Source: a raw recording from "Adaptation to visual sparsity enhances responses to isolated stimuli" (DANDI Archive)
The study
The authors image genetically targeted neurons of the motion-vision pathways in the optic lobe of living, head-fixed fruit flies while the fly views light and dark patterns. They ask how these neurons adapt to stimulus sparsity, that is, whether contrast changes are rare and isolated or dense.

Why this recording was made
It is one of many, covering several cell types. Here Mi1 neurons (ON-pathway medulla cells) of a female Drosophila, 2-7 days old (+;UASGC6f;R19F01), express the calcium sensor GCaMP6f (brighter = more calcium). One two-photon plane, 930 nm excitation. Top: fluorescence. Bottom: change from each pixel's median in the clip (grey none, white brighter, black dimmer). The clip is the first minute (0 to 59.69 s) of a 15 min recording; 4 raw frames are averaged into each of 195 frames, about 0.31 s apart at the stated 13 frames/s (the file also carries a conflicting rate of 3). Background subtracted, smoothed, fixed contrast; no bleaching correction by the clip's makers. Stimulus identity and times, and the scale, are not recorded. Speckle is photon noise; paired black and white edges may be tissue motion, faint stripes stray stimulus light. The clip was not chosen for its content and may be uneventful.
Question for this movie: does calcium in the Mi1 neurons change during this minute, and if so when, where and in which direction?

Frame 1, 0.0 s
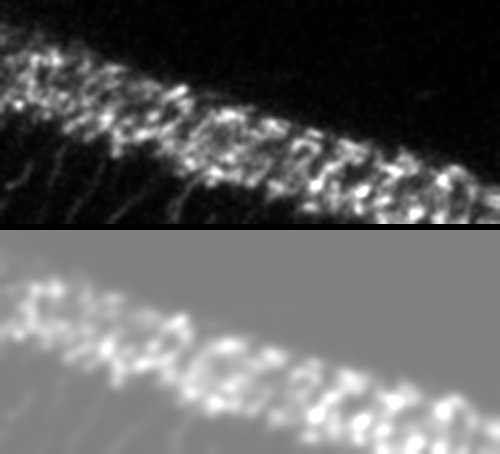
Mi1 neurons are columnar cells of the fly medulla, roughly one per column, so the population maps visual space. In other work, light reduces the glutamate that reaches Mi1 dendrites in layers M1 and M5 from lamina L1 cells, and Mi1 calcium rises. The inhibition that is lifted uses the chloride channel GluClα, but GABAergic inhibition through Rdl shares the job, since removing GluClα from single cell types does not abolish their ON responses (PMC6845231). Mi1 sends its output from M9-10 to the motion detector T4. The band here is one such layer, with packed arbors of many neighbouring cells, and the thin fibres leaving one side are probably their axons running between layers. With fibres on that side only, the band is probably the terminal layer M9-10, though M1 cannot be excluded. The experiment asks how the history of contrast, rare or dense, sets these cells' responsiveness.

At the start, GCaMP6f is brighter than its clip median in arbors along the whole band, and weakly in the fibres. The excess follows the arbors' shape without paired dark edges, so a sideways shift is unlikely. Calcium may be raised across all columns together, perhaps by earlier light or the onset of scanning, but later bleaching or a focus change could also give this. One frame cannot separate these; the speed of the fall will help.

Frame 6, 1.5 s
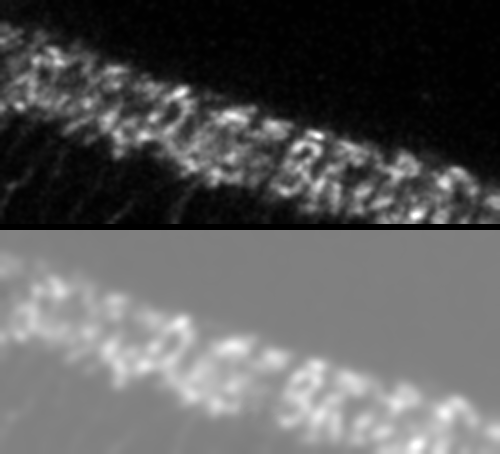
Calcium in the Mi1 arbors is now changing column by column, on top of a population-wide decline. GCaMP6f falls along most of the band within 1.5 s but stays above the clip median. Against this fall, a small patch at the band's fibre-free edge brightens at 0.3-0.6 s and is dim again by 1.2 s. Just beside it, a looped arbor spanning most of the layer's depth brightens at 1.2 s and stays bright at 1.5 s, while the strip next to it darkens.

These arbors keep their places, so opposite changes in neighbours are hard to explain by bleaching or a shift of the whole tissue, though a slight focus change could contribute. The likeliest cause is local calcium change: each column samples its own point in space, so a patterned stimulus could disinhibit one Mi1 cell while its neighbour's calcium is being cleared. The shared decline could be calcium returning from a common high level, or partly early bleaching.

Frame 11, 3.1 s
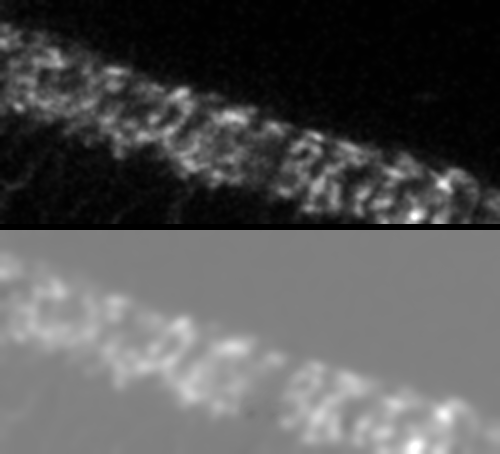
Calcium keeps rising and falling locally, with different Mi1 columns taking turns. GCaMP6f in the looped arbor that was bright at 1.5 s fades by about 2.2 s and stays lower. As it fades, a patch at the fibre-free edge beside it brightens at 2.2-2.5 s, then dims by 3.1 s. Toward the band's lower end, two arbor spots, one near the fibre-free edge and one deeper, jump at 2.5 s and are still bright at 3.1 s.

The strip between loop and patch sinks to its clip median, with specks just below it, while its neighbours remain above. Uniform bleaching would not produce this mixture, and rises lasting under a second fit GCaMP6f following brief calcium entry and clearance.

The active sites do not progress steadily along the band, which suggests separate light increments at different points in space rather than one moving edge, though the stimulus is unknown. The fibres also dim by 3.1 s, from lower calcium or a slight focus change.

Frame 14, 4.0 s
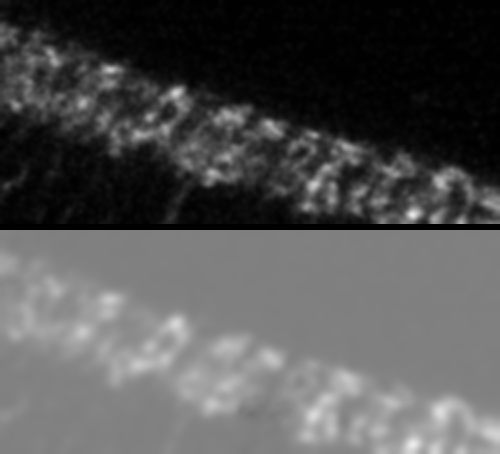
Mi1 calcium rises in another group of neighbouring arbors and is already falling within about 0.6 s. At 3.4 s GCaMP6f brightens together in the looped arbor bordering the low-calcium strip and in the branched arbor beyond it, toward the band's lower end. The loop dims first and is weak by 4.0 s, whereas the branched arbor fades more slowly. The strip itself stays near or slightly below its clip median, so these columns are again doing different things side by side. Probably a local light increment briefly disinhibited a few Mi1 cells, followed by calcium clearance and slower unbinding from GCaMP6f.

Elsewhere, a deep spot toward the upper end brightens at 3.7 s and persists, and a ring-shaped arbor near mid-band recovers at 4.0 s just as the central cluster dims. The fibre beneath that cluster becomes clearer from 3.4 s, which may be axonal calcium, but the tissue shifts slightly, so a small focus change could also reveal it.

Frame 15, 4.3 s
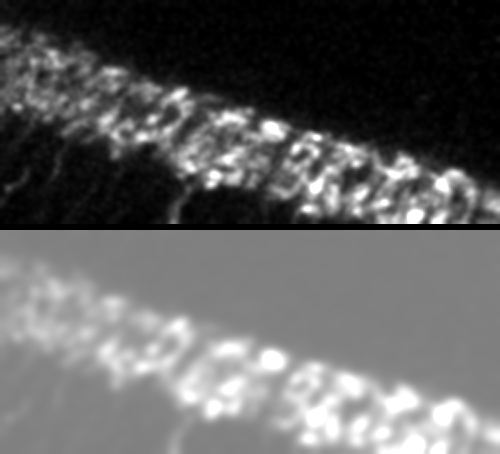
Calcium now rises in Mi1 columns along the whole band at once, the first shared increase since the clip began. Within 0.3 s mean GCaMP6f climbs by about 80%. It rises most, by roughly 60-120%, from mid-band to the lower end, where the loop that had faded by 4.0 s, the branched arbor, the patch at the fibre-free edge and the deep lower spots all brighten. The upper end rises less, by about a third. The low-calcium strip about doubles but stays dim, and still separates active neighbours.

At the same moment photon noise in the empty tissue-free field steps up by about half or more. This is probably stray light from a brighter screen, and makes a light increment the likely cause. In another Mi1 fly recorded from its start, the same kind of noise step accompanies a shared calcium rise, also at 4.3 s. More light would reduce inhibition of many Mi1 cells together.

The fibre beneath the central cluster also brightens, as expected if depolarisation and calcium entry extend into the axon. Fine processes look sharper too, so a slight focus shift may add to the rise. Bleaching alone cannot explain the earlier decline, since many arbors recover.

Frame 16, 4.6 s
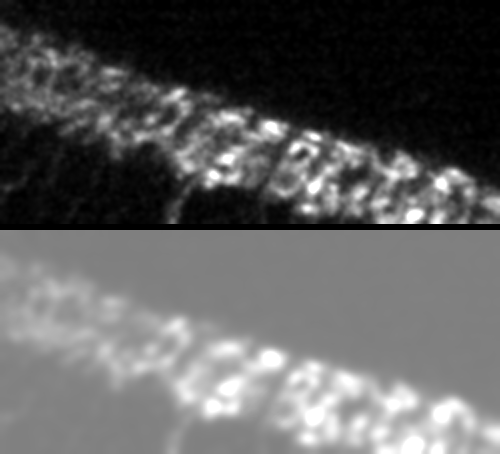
Calcium in the Mi1 population is now splitting by region: it is already falling in columns from the upper end to mid-band, but stays high toward the lower end. Within 0.3 s GCaMP6f drops in the upper arbors and in the ring-shaped mid-band arbor, though they remain above the clip median. In the central cluster, the side toward the upper end dims, while the patch at the fibre-free edge and a deeper spot stay bright. Most lower arbors hold nearly all of the rise seen at 4.3 s.

That persistence favours real calcium elevation over a one-frame focus jump. Because Mi1 columns map visual space, the lower cells may still be disinhibited by light while the others clear calcium, or they may simply have started from a larger response.

Focus is still not excluded: the fibres at the upper end nearly vanish and the central fibre changes outline, so slight tissue movement may exaggerate the regional difference.

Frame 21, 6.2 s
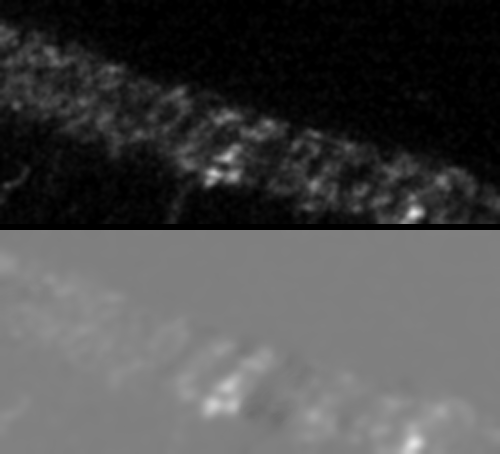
The shared Mi1 calcium rise is now ending, with calcium falling across the whole band over about 1.5 s. GCaMP6f drops steeply until 5.2 s, then more slowly, and the arbors keep their outlines as they fade. By 6.2 s the band holds little more than half of its level just before the rise at 4.3 s. Photon noise outside the tissue, which probably tracks stray screen light, stays at its raised level throughout, so Mi1 calcium seems to fall although the light has not. That fits a transient ON response followed by adaptation or recruited inhibition, with calcium clearance, better than the light going off or a focus jump. The lower columns, which held their rise at 4.6 s, fall furthest, so the regional split was a later decline from a larger response.

Two sites resist the fall: the deep spots of the central cluster and one deep spot near the lower end. The cluster brightens slightly again by 6.2 s, perhaps a new local disinhibition. Meanwhile the strip beside it sinks below its median from about 5.8 s, as does the adjoining loop. The central fibre is also dimmer than at 4.6 s, as expected if axonal calcium falls too.

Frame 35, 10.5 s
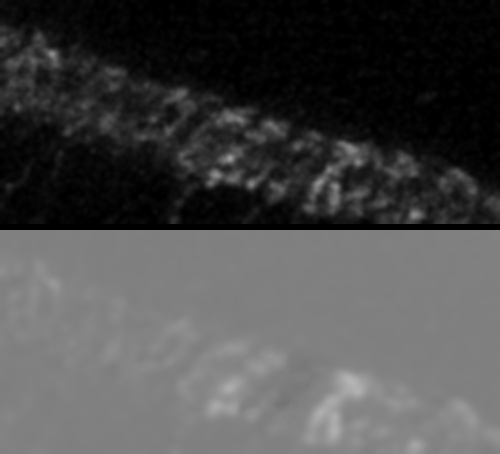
A calcium rise now travels through the Mi1 columns from the upper end into the lower half within about 0.6 s. After the decline continues to 6.8 s, GCaMP6f climbs first in the upper-end arbors at 7.1 s, peaks in the mid-band arbors at 7.4 s, and peaks in the lower loop and branched arbors at 7.7 s. The central cluster is passed over and brightens only at 8.3 s, together with the patch at the fibre-free edge, while both flanking groups are already falling. The low-calcium strip barely responds. The rise is about half as large as the shared one at 4.3 s.

Neighbouring columns sample neighbouring points in space, so this order suggests a bright edge or bar moving across the visual map. Photon noise outside the tissue does not change, so the whole screen probably did not brighten, and neither a uniform flash nor one focus jump gives such a sequence. The late cluster may have received its own light increment.

Calcium then clears over 1-2 s, first in the upper columns. The branched arbor rises again near 9.2 s and is still bright at 10.5 s while the adjoining loop stays dim, a local response. The strip returns to near its median, with faint spots appearing in it by 10.5 s.

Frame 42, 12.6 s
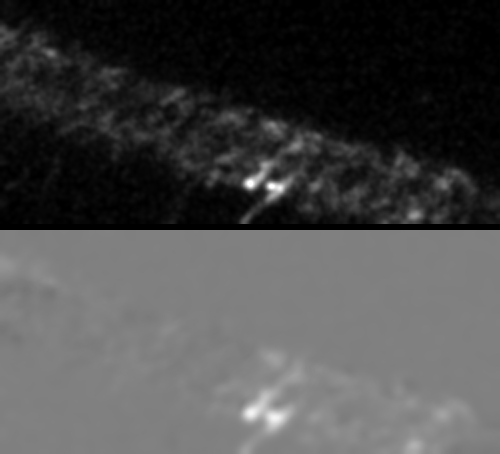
A single Mi1 terminal, or a pair of adjoining ones, now undergoes the largest relative calcium rise so far, inside the strip that had stayed low. At 10.8 s GCaMP6f strengthens slightly in the fibre entering there. By 11.1 s two deep spots jump together with the fibre and the oblique branches reaching toward the fibre-free edge. They climb to about six times their earlier level at 11.7-12.0 s, and at 12.6 s the spots are still very bright while the thinner branches fade.

The same spots were faintly visible in place at 10.5 s, and the tissue moves hardly at all during the jump. Calcium entering an axon and its terminal branches therefore explains this better than a new cell drifting into focus, although a slight change in depth may add to it. The neighbouring columns do not share the rise, so either a very local light increment or spontaneous activity of this one cell could cause it; unusually high GCaMP6f expression may exaggerate it.

Meanwhile the branched arbor fades from 10.8 s, lower-end arbors peak near 12.0 s and then dim, and the upper columns sink to about their medians. The low strip was therefore a quiet column, not an unresponsive gap.

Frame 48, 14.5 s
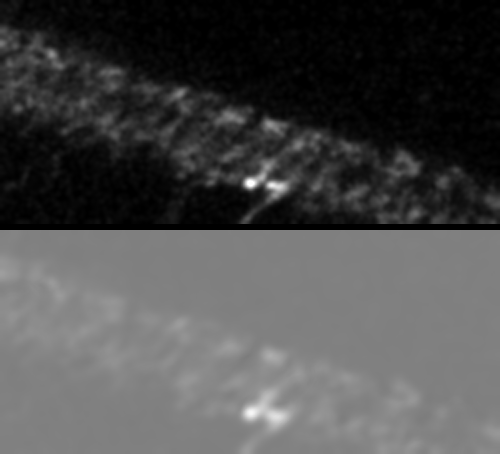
A calcium rise sweeps through the Mi1 columns from the lower half to the upper end in about 0.6 s, the reverse of the order seen at 7.1-7.7 s and about 6 s after it. At 13.2 s GCaMP6f rises in the lower columns and in arbors just above the bright terminal, while the upper end stays near or below its median. By 13.5 s the mid-to-upper arbors are strongest and the lower ones already dimmer; the upper end peaks at about 13.8 s. All then fade by 14.5 s but stay mostly above their medians.

Two sweeps in opposite directions suggest a bright edge or bar crossing the same part of visual space, first one way and then the other. Mi1 itself is not thought to be direction selective, so the direction would be carried only by the order in which its columns fire. A single focus jump would not give this order, although changing fibre outlines show slight movement.

The bright terminal keeps its own course: its two deep spots stay very bright over 3 s after onset and do not follow the sweep, while its branches fade. This weakens the idea of a brief light response; sustained spontaneous activity, slow calcium clearance or high indicator expression may contribute.

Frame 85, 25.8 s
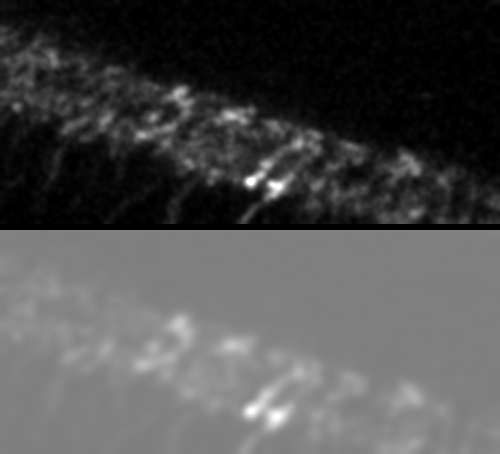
The Mi1 population responds again on a regular beat: shared rises near 20 and 26 s continue a spacing of about 6 s from those at 7.7 and 13.5 s. At 19.7 s GCaMP6f rises in the upper columns, at 20.0 s at mid-band, including the ring-shaped arbor, and at 20.3-20.6 s in the lower groups, so this sweep again runs from the upper end downward. Most columns then sink, and those beside the terminal, toward the upper end, fall below their medians by 21-24 s; the ring-shaped arbor brightens briefly at 23.1-23.4 s.

The next rise has a different order. The columns beside the terminal start at 24.9-25.2 s while both ends of the band stay mostly low, and by 25.8 s nearly the whole band has joined. A repeated pattern whose direction changes from one passage to the next would explain this, probably moving edges or bars.

The terminal's two spots stay bright and nearly flat for over 14 s, ignoring these rises. GCaMP6f unbinding is too fast to explain that, so its calcium is probably sustained by intrinsic activity or cell stress. The tissue shifts repeatedly after 15.6 s and may alter the terminal's brightness and branches, but its onset came without such a shift.

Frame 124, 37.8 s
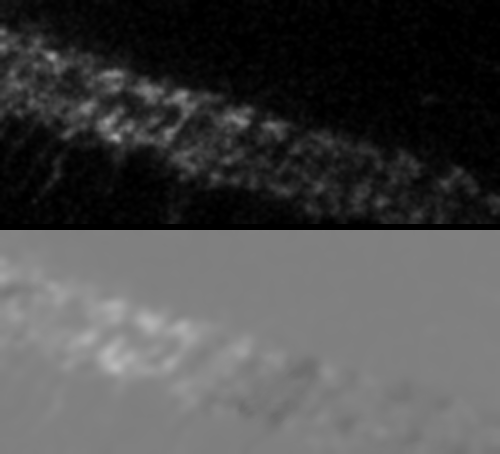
The bright terminal loses its long-lasting calcium signal while the rest of the Mi1 population keeps responding about every 6 s. GCaMP6f in the terminal's two spots and its fibre falls in steps from about 27 s, to less than half by 29.8 s, before the tissue shifts at 30.2 s. It then holds at a low level and disappears at 32.6-33.2 s, partly as the tissue shifts back; it returns faintly at 34.8 s and is gone again by 35.7 s. The first and larger part of this fall is thus probably a real loss of calcium, and the high state was not permanent, which weakens cell stress as its cause.

At 31.7 s the upper columns rise strongly, followed at 32.0 s by mid-band and at 32.3 s by the lower groups, another sweep from the upper end. A single lower-end arbor spanning the layer brightens alone at 33.8 s. From 35.7 to 36.9 s most columns sit at or below their medians. At 37.5 s mid-band and some lower columns rise, and by 37.8 s the upper-to-mid-band arbors, so the direction is now reversed, as at 13.2 s.

The resting level between responses has fallen slowly, partly from bleaching perhaps, but the rises themselves remain strong and ordered, as expected from repeated light increments crossing the visual map.

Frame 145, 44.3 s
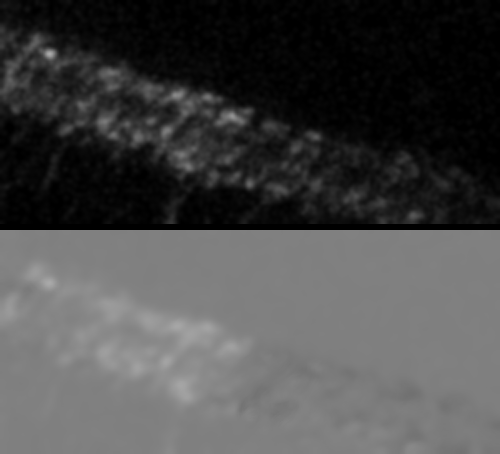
Two more calcium rises cross the Mi1 band in opposite directions, with a very low state between them. The rise under way at 37.8 s reaches the upper end at 38.2 s, completing a passage from the lower half upward. GCaMP6f then falls by 38.8 s, as fast as expected for clearance after a brief drive, and sinks slowly until most of the band is below its clip median at 41.2 s.

At 42.2 s an oblique strip spanning the layer, just beside the still-low terminal columns, brightens at both its deep and fibre-free ends, and by 43.1 s only a patch at the fibre-free edge remains. At 43.7 s the upper end rises, together with an oblique row at mid-band and the loop in the quiet columns. At 44.0 s the upper columns are high as far as an oblique border, and by 44.3 s the border lies at that strip, while the terminal columns and lower end are at or below their medians.

This front, moving column by column about 6 s after the previous one, fits a bright edge entering the visual map, better than bleaching or focus. The central fibre sharpens at 42.2 s but was also clear at 38.8 s with its neighbours low, so its visibility is a poor guide to axonal calcium.

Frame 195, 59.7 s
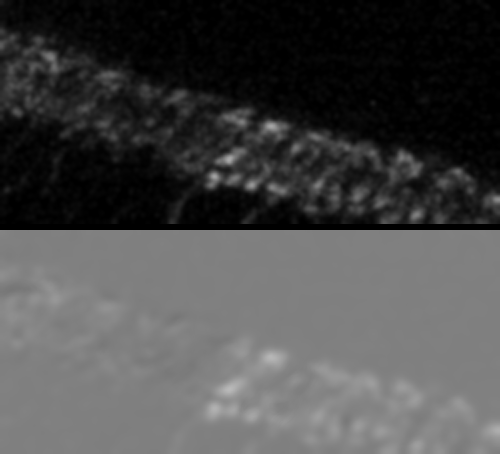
The Mi1 columns respond twice more on the 6 s beat, then begin a slower rise that is off it. The sweep of 44.3 s first continues into the lower columns at 44.6-44.9 s, leaving the loop and a lower-end patch bright until about 45.2 s. After a low state, the strip beside the quiet columns brightens alone near 49 s. At 49.8-50.2 s the centre and then the whole band follow, with little order between the ends, much like the event at 25.2-25.8 s.

At 56.0 s the upper-end columns rise strongly as far as an oblique border spanning the layer, and the fibres beneath them brighten too, so axonal calcium probably rises there. The border advances past mid-band by 56.3 s and separate lower groups join by 56.6 s; by 57.2 s nearly all have fallen. Relative to the low level before it, this is the strongest event on the beat.

From 58.5 s calcium climbs gradually over about 1 s, most in the lower half and in the long-quiet columns, with an oblique line of spots at their border, and is still high at 59.7 s. These columns thus remain responsive. The slower, lasting rise comes too early for the next beat and may answer a different stimulus. Bleaching or one focus shift explains none of these orders.

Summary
Mi1 cells form an array of columns that each sample one point of visual space. In other work, light lowers the glutamate reaching Mi1 from L1, and lifted glutamatergic and GABAergic inhibition lets Mi1 calcium rise (PMC6845231). Here GCaMP6f starts high along the whole band and declines within seconds, while small groups of columns take turns brightening. At 4.3 s nearly all columns rise together, as photon noise outside the tissue steps up and stays up, probably stray light from a brighter screen; calcium then falls within about 2 s although that light does not. From 7.4 s the population responds on a regular beat of about 6.1 s, nine times to 56.3 s. Every second response runs from the upper to the lower end within about a second; of the others, those at 13.2 and 37.5 s run the opposite way and those at 25.2 and 49.8 s start at the centre. One terminal, or an adjoining pair, stays very bright from 11 to about 28 s and ignores the beat. A slower rise, off the beat, begins at 58.5 s and is strongest in the lower half. A repeating pattern of moving bright edges probably drives the ordered responses, but the stimulus itself is not recorded.

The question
Yes, calcium very probably changes repeatedly, in both directions. Increases come at 4.3 s (whole band), then at 7.1-7.7, 13.2-13.8, 19.7-20.6, 25.2-26.2, 31.7-32.3, 37.5-38.2, 43.7-44.9, 49.8-50.5 and 56.0-56.6 s, and again from 58.5 s. Each is followed by a decrease over about 1-2 s, the largest at 4.6-6.8 s. The resting level also falls to about a quarter between 4 and 42 s and is then nearly flat. The regular beat and the alternating order across columns are the best evidence, because neither bleaching, tissue movement nor one focus shift would produce them. The step in stray light makes a light increment the likely cause at 4.3 s; for the later beat the cause is inferred only from its regularity and order. Without stimulus records, neither adaptation nor sparsity effects can be judged.

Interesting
1. The order in which columns rise changes from passage to passage and appears to repeat every four, about 24.5 s. The direction of a moving edge would be present across the Mi1 array before T4 extracts it. Confidence: high for the beat, moderate for the four-step repeat, which is seen barely twice. Stimulus records would test it.

2. One terminal stays bright for about 17 s and does not follow the beat. Its onset near 11 s comes without displacement, and more than half of its fall (27-29.8 s) precedes the tissue shift at 30.2 s; its final disappearance at 33.2 s coincides with a second shift. This favours a real, probably intrinsic, calcium state in one cell. Confidence: moderate. Volumetric imaging with a calcium-insensitive red marker, in darkness, would test it.

3. Between the early and late passages the responses grow relative to the resting level, from about 0.4-0.6 to 0.9-1.8 times it. Uniform bleaching would leave this ratio unchanged, so resting calcium may be falling or gain rising. Confidence: low, since stimuli may differ. Repeating one identical edge over minutes would test it.

